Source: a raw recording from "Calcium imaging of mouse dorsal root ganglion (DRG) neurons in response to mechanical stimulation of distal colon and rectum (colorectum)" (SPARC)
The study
The authors image dorsal root ganglia (DRG), ex vivo and still connected to the distal colon and rectum, to characterise how colorectal sensory neurons respond to mechanical and chemical stimuli and where those neurons lie. Mice express the calcium indicator GCaMP6f (brighter when calcium rises) in VGLUT2 neurons.

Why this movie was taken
It is one of many recordings across ganglia, mice and stimuli; mechanical stimulation came before chemicals. This is the T13 ganglion of a male, 20.8 weeks old, zymosan group (not explained in the record). The file name suggests graded distension, steps from 15 to 60 mmHg, but this is not certain; onset times are not recorded. Top: widefield GCaMP6f fluorescence, reduced in size. Bottom: the same field, aligned, showing each spot's rise over baseline relative to its surroundings (black none, white 4%), lightly smoothed in space and time. It hides changes shared by the whole field; movement, focus shifts or drifting debris can light it up, and rings or crescents are probably dust. Only a small share of the neurons serve the colon. 175 frames, 0 to 34.8 s, one kept in 12, so brief events can be missed. Scale not recorded; the record's frame rate does not fit this file.

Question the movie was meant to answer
Do any cells in this ganglion change their calcium signal during the recording, and if so which, when and for how long?

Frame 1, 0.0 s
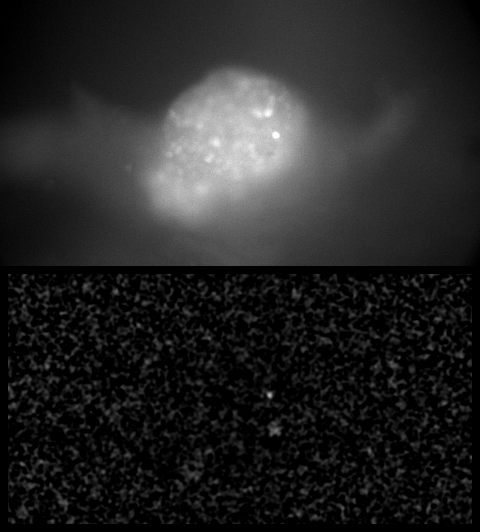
This is a T13 dorsal root ganglion, a capsule packed with sensory cell bodies wrapped in satellite glia. Each neuron sends one branch to the periphery and one to the spinal cord, and the hazy strands leaving either side of the ganglion are probably its nerve and root. In colorectal afferents, stretch opens mechanosensitive channels in the gut-wall endings. Spikes then travel to the ganglion and can invade the soma, where voltage-gated calcium channels let calcium in and GCaMP6f brightens. Distension, if that is the stimulus here, asks which few of these VGLUT2 neurons serve the colon, and at what pressure they are recruited.

At the start, most of the ganglion shows no local calcium rise above noise. The scattered bright somata in the raw view differ in resting fluorescence, which may reflect more indicator, higher resting calcium, poor health or shallower depth, so brightness alone does not mean firing. Two spots already exceed baseline: a compact one close to the brightest soma, and a broader, fainter one nearer the ganglion's lower margin. A still weaker patch lies in the lower lobe. The first two could be neurons with spontaneous activity or calcium decaying from earlier firing, but slight movement or focus change, especially beside so bright a cell, could look the same. Their time course should help decide.

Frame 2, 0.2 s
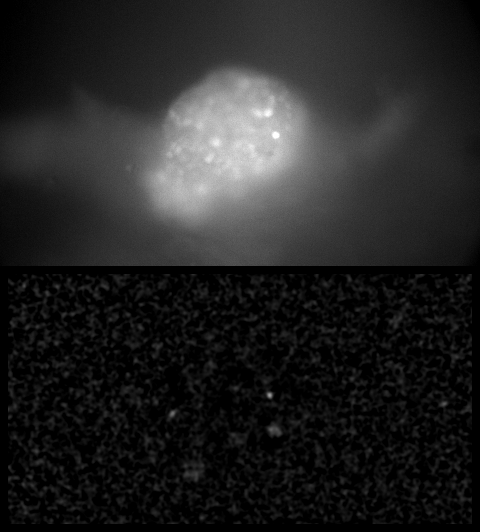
One candidate neuron at the ganglion's left margin, among a cluster of small somata, may be starting a calcium transient: a compact signal stands above noise where there was none 0.2 s ago. GCaMP6f can rise within about this time after a short burst of spikes, so firing that invades the soma would fit. The spot is slightly elongated and sits near the edge, however, and a weaker one appears outside the ganglion where no soma is expected, so movement or debris remains possible. If it is calcium, it should persist and then decay over roughly a second or more.

The two earlier spots hold their places at about the same strength, and the lower-lobe patch is still faint and diffuse. Their persistence argues against random noise, but does not separate slow calcium decay from a small displacement. The rest of the ganglion shows no local response, and nothing here ties the new signal to distension.

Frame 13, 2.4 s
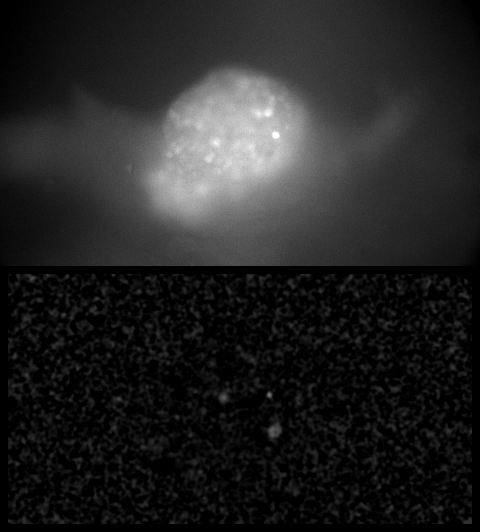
A neuron near the middle of the ganglion is probably beginning a calcium rise: its round signal lifts out of the noise from about 1.6 s and reaches 1% over its surroundings by 2.4 s. This gradual onset would fit spikes invading the soma, with calcium building up as they repeat, though a slow focus change cannot yet be excluded.

The left-margin candidate peaks at 0.4 s, halves by about 1.2 s and is gone by 2.0 s. A brief burst followed by calcium clearance would produce this: in other DRG recordings GCaMP6f returns to baseline within 1 to 2 s of a spike [PMC6513768]. The diffuse lower-lobe patch also fades, between 1.6 and 2.4 s.

The broader lower-margin signal has not changed, holding at about 1%. That fits neither decay from earlier firing nor irregular spiking, so either very regular activity or a slow optical change could hold it there. The compact spot beside the brightest soma dims to a third by 1.8 s and partly returns by 2.4 s. It lies clear of that soma, and no matching loss appears on the soma's far side as a moving edge would give, so a small neighbouring cell with fluctuating calcium now looks more likely. These scattered, unsynchronised changes do not look like a common response to distension.

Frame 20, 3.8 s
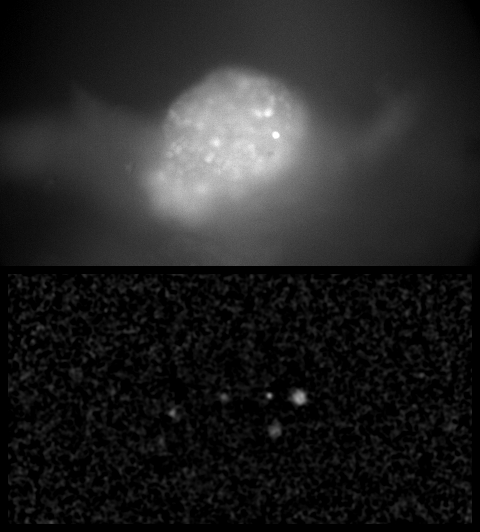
A neuron at the ganglion's right margin, just beyond the brightest soma, is building up calcium, most likely because it is firing repeatedly. Its signal has a weak foot from about 2.2 s, then climbs steeply from 3.0 s to become the strongest in the ganglion by 3.8 s, at about 2% over its surroundings. A single GCaMP6f transient usually peaks within about 0.1 to 0.2 s in other neurons, so a climb this long suggests successive spikes adding calcium faster than it is cleared, although the smoothing stretches it somewhat. The signal stays round and soma-sized, without a crescent along the capsule edge, which argues against movement.

A small signal also returns at the same place among the left-margin somata from 3.2 s, probably the earlier candidate firing again. The mid-ganglion signal peaked near 1% from 2.6 to 3.6 s and is only starting to weaken, while the lower-margin signal stays level. The two late onsets are close in time and could share a drive such as distension, but coincidental spontaneous firing is equally possible.

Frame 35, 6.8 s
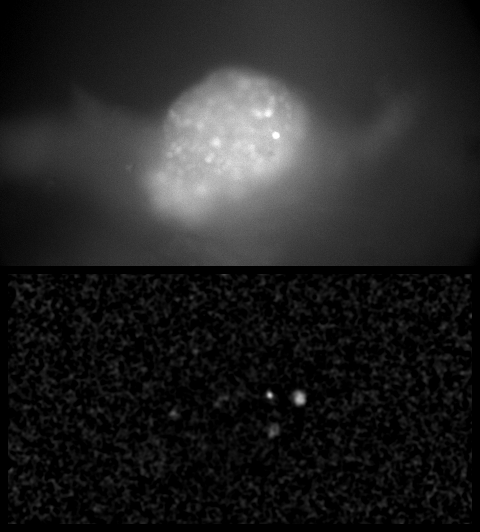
The right-margin neuron has stopped climbing and now holds a plateau, staying near 2%, the level it reached at 3.8 s. In other DRG somata a GCaMP6f transient returns to baseline within 1 to 2 s [PMC6513768], so steady firing is probably balancing calcium entry against clearance. Slow clearance in a large soma, or a lasting focus shift at the ganglion's edge, could also hold it up. The lower-margin signal likewise stays level.

The mid-ganglion neuron lets its calcium fall by 4.4 s and partly recovers from about 5.0 s. Meanwhile a second, smaller site one spot-width away rises from about 4.2 s to 1% near 5.8 s. The two together make the apparent streak: each keeps its own place, so two neighbouring cells fit better than one drifting object. The left-margin signal fades by 5.2 s and returns from 6.4 s, again at its own place, as repeated brief bursts would. The compact spot beside the brightest soma rises to 2.6% at 4.4 s and keeps fluctuating without moving, which favours a small active cell over edge movement.

The whole ganglion slips very slightly at 4.6 s, far too little to create these signals. Apart from the second mid-ganglion site no further cells join, so nothing here shows broad recruitment by a pressure step.

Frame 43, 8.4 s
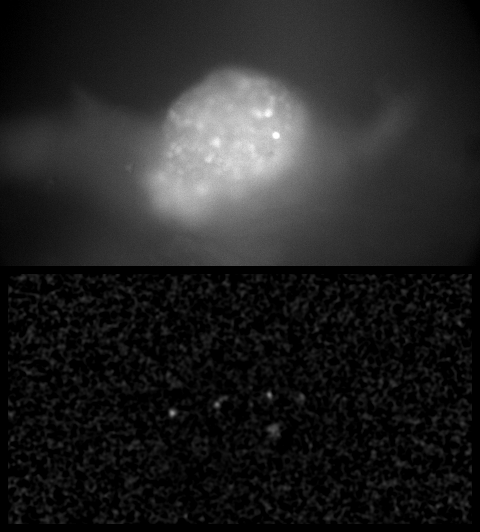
The right-margin neuron has probably stopped firing or slowed sharply, and its calcium is being cleared by pumps and buffers. The signal is still strong at 7.0 s, clearly weaker by 7.4 s, then trails off to a small remnant at 8.4 s. This fast-then-slow fall fits GCaMP6f decay after spiking ends, and makes slow clearance an unlikely cause of the earlier plateau: a soma that empties in about a second needs continued calcium entry to stay up for 3 s. The episode thus lasted about 4 to 5 s from its steep onset near 3.0 s. A focus shift that reversed is less likely, since the lower-margin signal changes little meanwhile.

The left-margin candidate strengthens gradually to a compact spot, probably renewed firing. In mid-ganglion the smaller of the two neighbouring cells strengthens sharply from 7.6 s while the larger one wanes, giving the streak a bright end and a fading tail. Signals rising while others fall argue against one shared drive acting on all of them, although distension-sensitive neurons can differ in threshold and adaptation.

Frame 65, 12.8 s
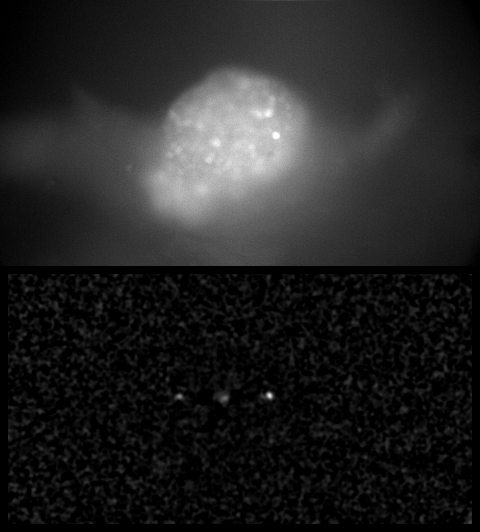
The ganglion's earlier active cells fall quiet while others come up. The right-margin neuron partly recovers at 9.2 s, possibly a few more spikes, then fades by 10.6 s. The lower-margin signal halves between 9.4 and 10.2 s and then trails away over more than 2 s, slower than clearance in the right-margin neuron, so a gradual optical change there remains possible. The left-margin candidate also decays away.

The larger mid-ganglion neuron comes back abruptly from 9.4 s, in the same place as its rise at 2.4 s, and holds near 1% through 12.8 s as its smaller neighbour fades. Return to one site favours a single neuron resuming sustained firing over drifting material. From 11.8 s another spot emerges at the left margin, in a different soma from the earlier candidate.

The spot beside the brightest soma becomes the strongest, still fluctuating but fixed in place. The ganglion slips slightly near 9.6 and 11.2 s, by a few hundredths of a soma width, and shifts that small change these spots by only a few tenths of a percent at most. The exchange of active cells is therefore probably physiological, yet it shows no coordinated recruitment by distension.

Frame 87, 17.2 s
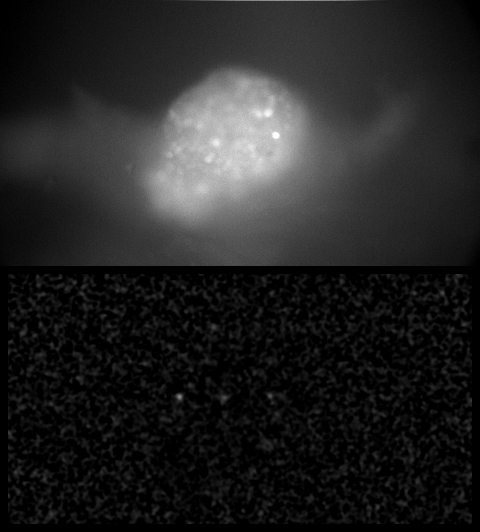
The left-margin neuron that came up near 11.8 s now looks like the steadiest active cell. It strengthens to about 2% at 15.6 s and eases to about 1.4% by 17.2 s, so its calcium has stayed raised for over 5 s, probably because repeated spikes replace what pumps and buffers remove. The mid-ganglion neuron also stays up in the same place at about 1% until 16.6 s, then begins to weaken, which would fit slowing activity.

The spot beside the brightest soma fades progressively from 12.8 s, is almost gone by 15.8 s and returns at 17.2 s. A decline of about 3 s is slower than GCaMP6f decay alone, so firing in a small neighbouring cell probably winds down rather than stops. Displacement of the bright soma's edge is now unlikely: the spot does not move, and no opposite change appears across that soma.

No new neuron clearly joins, so activity stays sparse and unsynchronised, without evidence of recruitment by a pressure step.

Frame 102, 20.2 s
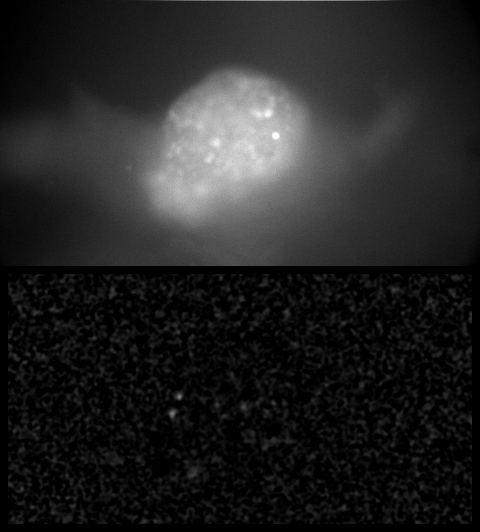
Two neighbouring neurons at the ganglion's left margin now both carry raised calcium. The one active since about 11.8 s weakens around 17.6 to 18.2 s, recovers by 18.8 s and holds, so its elevation has lasted some 8 s, probably through repeated spikes at a varying rate. The cell just below it rises at 17.4 s, drops almost to nothing at 18.4 s, then climbs again to 1.4% by 20.2 s. A brief burst followed by renewed firing would fit, and it lies exactly where the earlier left-margin candidate was, so it is probably the same cell.

The mid-ganglion neuron falls towards noise by 18.8 s, probably as firing stops and calcium is cleared, and the spot beside the brightest soma fades as well. Faint signals begin in mid-ganglion and the lower lobe by 20.2 s.

The whole ganglion shifts at 17.6 s by about a twentieth of a soma width and stays there, as a pull from the attached tissue could do, while its somata remain about as sharp. Because the lower cell rises, falls and rises again while the tissue holds its new position, displacement does not explain it. Two adjacent active cells are not by themselves evidence of recruitment by distension.

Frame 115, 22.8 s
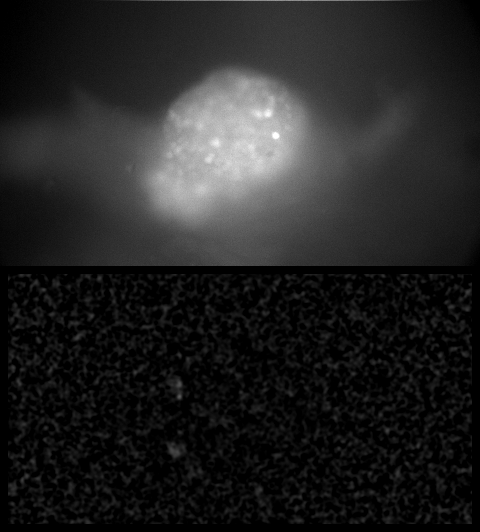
Two mid-ganglion neurons probably fire overlapping brief episodes. One peaks at 20.6 s; the other, at the small site active between about 4 and 10 s, climbs until 21.6 s. Both fall sharply by 22.4 s, though the second keeps a weak remnant. The rise and fall over roughly 2 s would fit short trains of spikes followed by calcium clearance. Their overlap could mean a shared input, but the peaks are a second apart and the tissue is still throughout, so they look largely independent.

The lower left-margin neuron loses its calcium signal by about 21.2 s. Its upper neighbour declines to about half but does not stop: it is still raised at 22.0 s and recovers to 1% by 22.6 s, an elevation of 11 s so far.

From about 21 s, broader patches appear above that cell and where the lower lobe joins the ganglion. They could be deeper, blurred neurons or a slight change in depth.

The ganglion slips back at 22.6 s, 5.0 s after its shift at 17.6 s. Graded distension in comparable preparations uses 5 s steps [PMC6513768], so the attached colon may have pulled on the tissue during one step. The lower left-margin and mid-ganglion activity does not last through that period.

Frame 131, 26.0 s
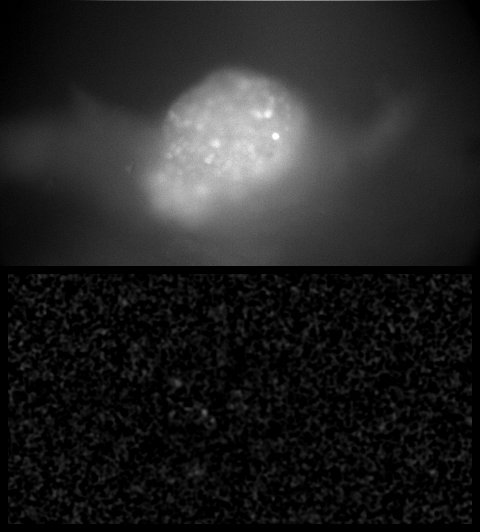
One neuron in the upper left-margin cluster now looks more likely to hold raised calcium, probably through low-rate, repeated spiking. Its signal stays at one site near 0.9% from 22.8 to 26.0 s and narrows from a diffuse patch to a compact, soma-sized spot. An elevation of about 5 s since 21 s that outlasts its neighbours fits a cell better than a focus change. The neuron just below it falls to noise by 23.8 s, ending an elevation of about 12 s.

The whole ganglion jumps at 24.2 s by about a tenth of a soma width, twice the shift at 17.6 s, and stays displaced. If distension pulls on the tissue, a stronger pull fits a higher pressure step. The patch where the lower lobe joins the ganglion fades from 24.4 s, just after the jump, so displacement may account for it; another broad patch appears deeper in the lobe at 25.0 s.

In mid-ganglion, one compact spot is weakly raised before the jump and strengthens at 25.4 s; a second, nearby spot rises from 25.0 s and is the stronger by 26.0 s, while a partial ring surrounds the first. The ring suggests slight displacement around a bright resting soma, but the second spot's steady growth in still tissue fits a neuron starting to fire. Still, no group of cells rises together as pressure recruitment would predict.

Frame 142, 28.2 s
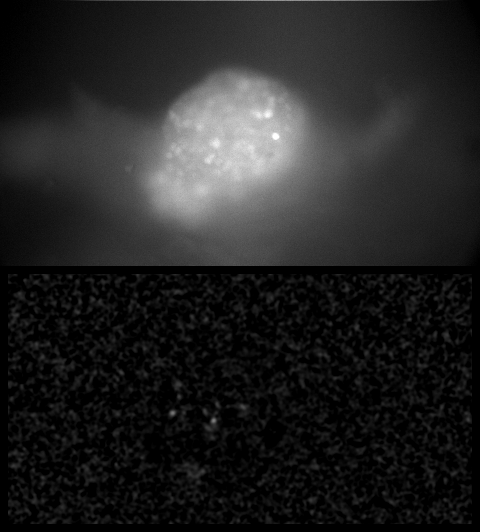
One small neuron in the left-margin cluster is in a new calcium rise: its signal emerges from about 25.6 s, steps up after 27.2 s and holds near 1.2% to 28.2 s. It lies where the cluster's lower cell was active before, so repeated spikes in that same neuron probably sustain it. The upper-left neuron weakens to about two thirds by 27.2 s but does not switch off, while the cell between them is raised from 26.4 to 28.2 s, strongest at 26.8 s.

In mid-ganglion, the compact spot peaks at 26.4 s and wanes to less than half as its neighbour, where the partial ring was, becomes dominant by 27.8 s. The ganglion holds its displaced position throughout, so movement does not explain this exchange, and two cells active in turn are more likely.

A broader mid-ganglion patch rises to a peak near 27.2 s and then weakens, and the lower-lobe patch persists. Onsets remain staggered within what may be a pressure step, with no clear sign of shared recruitment.

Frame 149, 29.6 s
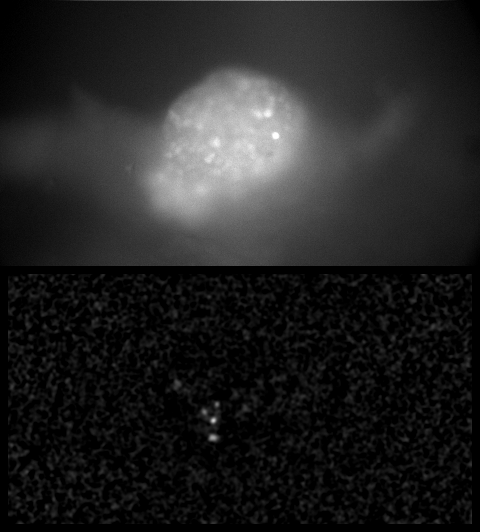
Four neighbouring mid-ganglion sites now brighten almost together, the nearest thing to a coordinated event so far. The site dominant at 28.2 s and its two fainter companions sharpen by 29.2 s. A fourth, just below them, is faint until 28.6 s, clear at 29.0 s and still climbing at 29.6 s. Calcium entering a small group of neurons as they spike could rise this fast, and a shared input could synchronise them.

The ganglion returns to its former position at 29.0 to 29.2 s, 5.0 s after the jump at 24.2 s, as if a pressure step had just been released. The timing makes movement an obvious alternative for the group. However, the fourth site began to rise just before the return and keeps climbing after it, has no bright resting soma, and was quiet when the tissue last held this position near 23 s. It is therefore the best candidate for a newly firing cell, perhaps one that fires as pressure falls, although one such coincidence proves little.

The left-margin neuron fades from 28.4 s and is gone by about 29.0 s, so its episode lasted about 3.5 s. The lower-lobe patch fades too, while the upper-left neuron recovers by 29.6 s.

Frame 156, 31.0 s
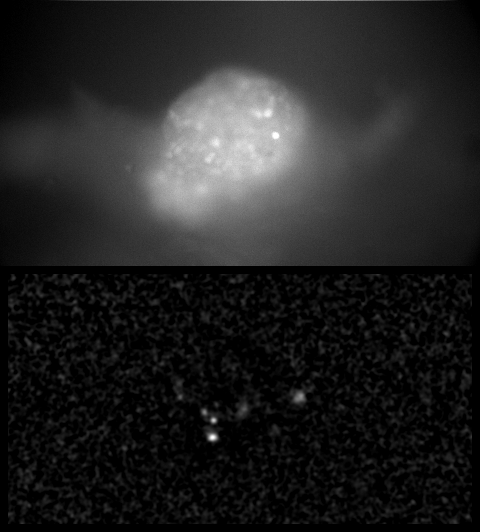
The right-margin neuron just beyond the brightest soma is probably starting a second firing episode, about 27 s after the onset of its first. Its calcium signal appears from 29.6 s, wavers below 1% until 30.8 s, then climbs to a clear, round patch by 31.0 s. Sparse spikes giving way to faster firing could produce this profile, and recurrence in what looks like the same soma favours a real active cell over debris.

The lowest neuron of the mid-ganglion group strengthens until about 30.0 s and then holds as the strongest signal. Its two nearer companions persist while the uppermost falls to less than half, so the four no longer behave as one unit. The tissue is now still and back close to where it was when these sites were much weaker, so displacement is a poor explanation and independent firing more likely.

A broad, elongated patch strengthens toward mid-ganglion from 30.4 s, perhaps a deep, blurred neuron. More sites are now active together, but they gather after the ganglion has sprung back rather than while it was displaced. If displacement marks distension, this is activity at or after release, or simply spontaneous.

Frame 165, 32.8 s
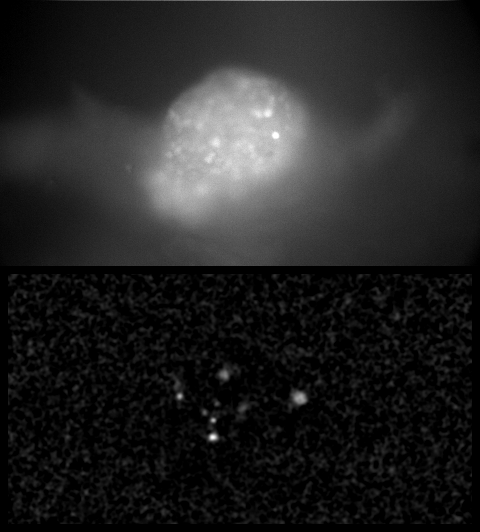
A further neuron in the upper middle of the ganglion is probably starting to fire. Its calcium signal is barely visible at 31.8 to 32.0 s, then grows to a round, soma-sized patch by 32.8 s, suggesting spikes adding calcium faster than it is cleared. No bright resting soma sits there in the raw view, so an edge displacement is unlikely, although a deeper cell drifting into focus is not excluded.

The right-margin neuron keeps building gradually and reaches its earlier plateau, so its second episode also looks like sustained firing. The upper left-margin neuron, active from about 12 to 24 s, strengthens again until about 31.8 s and then holds. The lowest mid-ganglion neuron stays high, some 3.6 s after its onset, while its nearer companion weakens, again separating the two.

Well-separated cells are now elevated together, more than at any earlier point. Staggered pressure thresholds fit this order poorly, because the ganglion has not been visibly pulled since 29.2 s. Overlapping spontaneous firing, or delayed activity after a distension, fits better.

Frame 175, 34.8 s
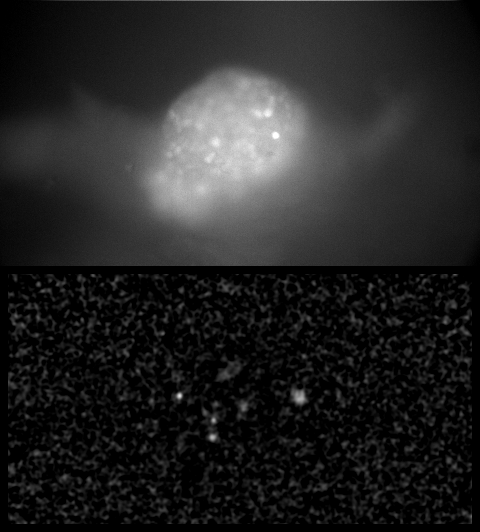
The upper-middle neuron completes a brief firing episode. Its calcium signal sharpens to a compact peak by 33.6 s, weakens from 34.0 s and leaves a broader, fainter patch at 34.8 s. A rise and fall over about 3 s fits a short spike train followed by clearance, while the residual haze may be deeper, blurred tissue.

The right-margin neuron instead holds its plateau, slightly higher than the first, so its second episode has lasted about 5 s and is cut off by the end of the recording. The left-margin neuron strengthens by 34.4 s, probably firing faster, as the lowest mid-ganglion neuron slowly wanes. The last frame is noisier, probably because smoothing has fewer frames to average, so its faintest changes mean little.

Overall, a handful of neurons probably change their calcium for about 1 to 12 s each, most convincingly the right-margin cell, which does so twice. None keeps time with the four periods, each about 5 s, in which the ganglion was displaced. If those mark the pressure steps, this activity is largely independent of distension; without recorded stimulus times that remains an inference.

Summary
In a DRG, spikes from peripheral endings can invade the soma and open calcium channels, brightening GCaMP6f; clearance then dims it. Here activity is sparse, small (about 1 to 5%) and staggered.

- Right-margin neuron: it climbs from 3.0 to 4.0 s, holds until 7.0 s and largely clears by 8.4 s, with a small rebound at 9.2 s. It rises again from 29.6 s and is still high at 34.8 s.
- Left-margin pair: the upper cell is raised from 11.8 to about 24 s, briefly near 27 s and from 30.6 s. The lower cell has separate bouts at the same site near 0.4, 4, 8, 18, 20 and 26 to 29 s.
- Small cell beside the brightest soma: raised, fluctuating, until about 16 s and briefly at 17.4 s.
- Mid-ganglion: one neuron is raised from 1.6 to 5 s, partly from 6 to 8.6 s, and from 9.4 to 18.6 s. A group brightens from about 29 s; its lowest member stays up to the end.
- Upper-middle neuron: it rises from 31.8 s, peaks at 33.6 s and falls.
- Lower-margin signal: flat at 1% for 9 s, gone by about 14 s.

The whole ganglion also shifts slightly in four periods, about 4.6 to 9.6, 11.2 to 16, 17.6 to 22.6 and 24.2 to 29.2 s, the last the largest.

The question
Yes, some cells change. The right-margin, upper left-margin, upper-middle and lowest mid-ganglion neurons are the most convincing: their signals keep their place and reach 2 to 6%, whereas a displacement larger than the residual movement would change those spots by about 0.2% or less. The lower left-margin cell, the mid-ganglion neuron, the lowest cell's nearest companion and the cell beside the brightest soma are probable. The lower-margin signal, the remaining mid-ganglion spots and the lobe patches could be optical.

The four shifts probably mark distension. Graded distension in comparable work uses 15, 30, 45 and 60 mmHg for 5 s each [PMC6513768]; another distension recording of this ganglion shows nearly the same late shifts, and a shear recording shows one long shift instead. No cell here follows all four periods, or the last three, as low- or high-threshold afferents should. The movie therefore gives no evidence of distension-driven recruitment. Brief spikes could be missed, stimulus times are inferred, and colon supply was not traced.

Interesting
1. The right-margin neuron starts before the first shift and again after the last, so pressure probably does not drive it. It and the left-margin and upper-middle cells are also active, at other times, in the shear recording, which suggests ongoing firing. Confidence is moderate. Test: long recordings without stimulus, then nerve block. Intrinsic somatic bursting should survive.

2. The strongest late activity (lowest mid-ganglion, right-margin, upper left-margin and upper-middle cells) begins between about 29 and 32 s, around and after the final release. An off-response or after-discharge is possible, but this happens once, so confidence is low. Test: repeat single 60 mmHg steps and align the traces to release.

3. The calcium plateaus are long for colorectal afferents, which often fire only a few spikes near threshold, with GCaMP6f recovering in 1 to 2 s [PMC6513768]. Repeated spiking blurred by the sampling is likely, but slow calcium release or gradual focus drift could contribute. Confidence is moderate. Test: full-rate imaging with intracellular recording, then sodium-channel block.

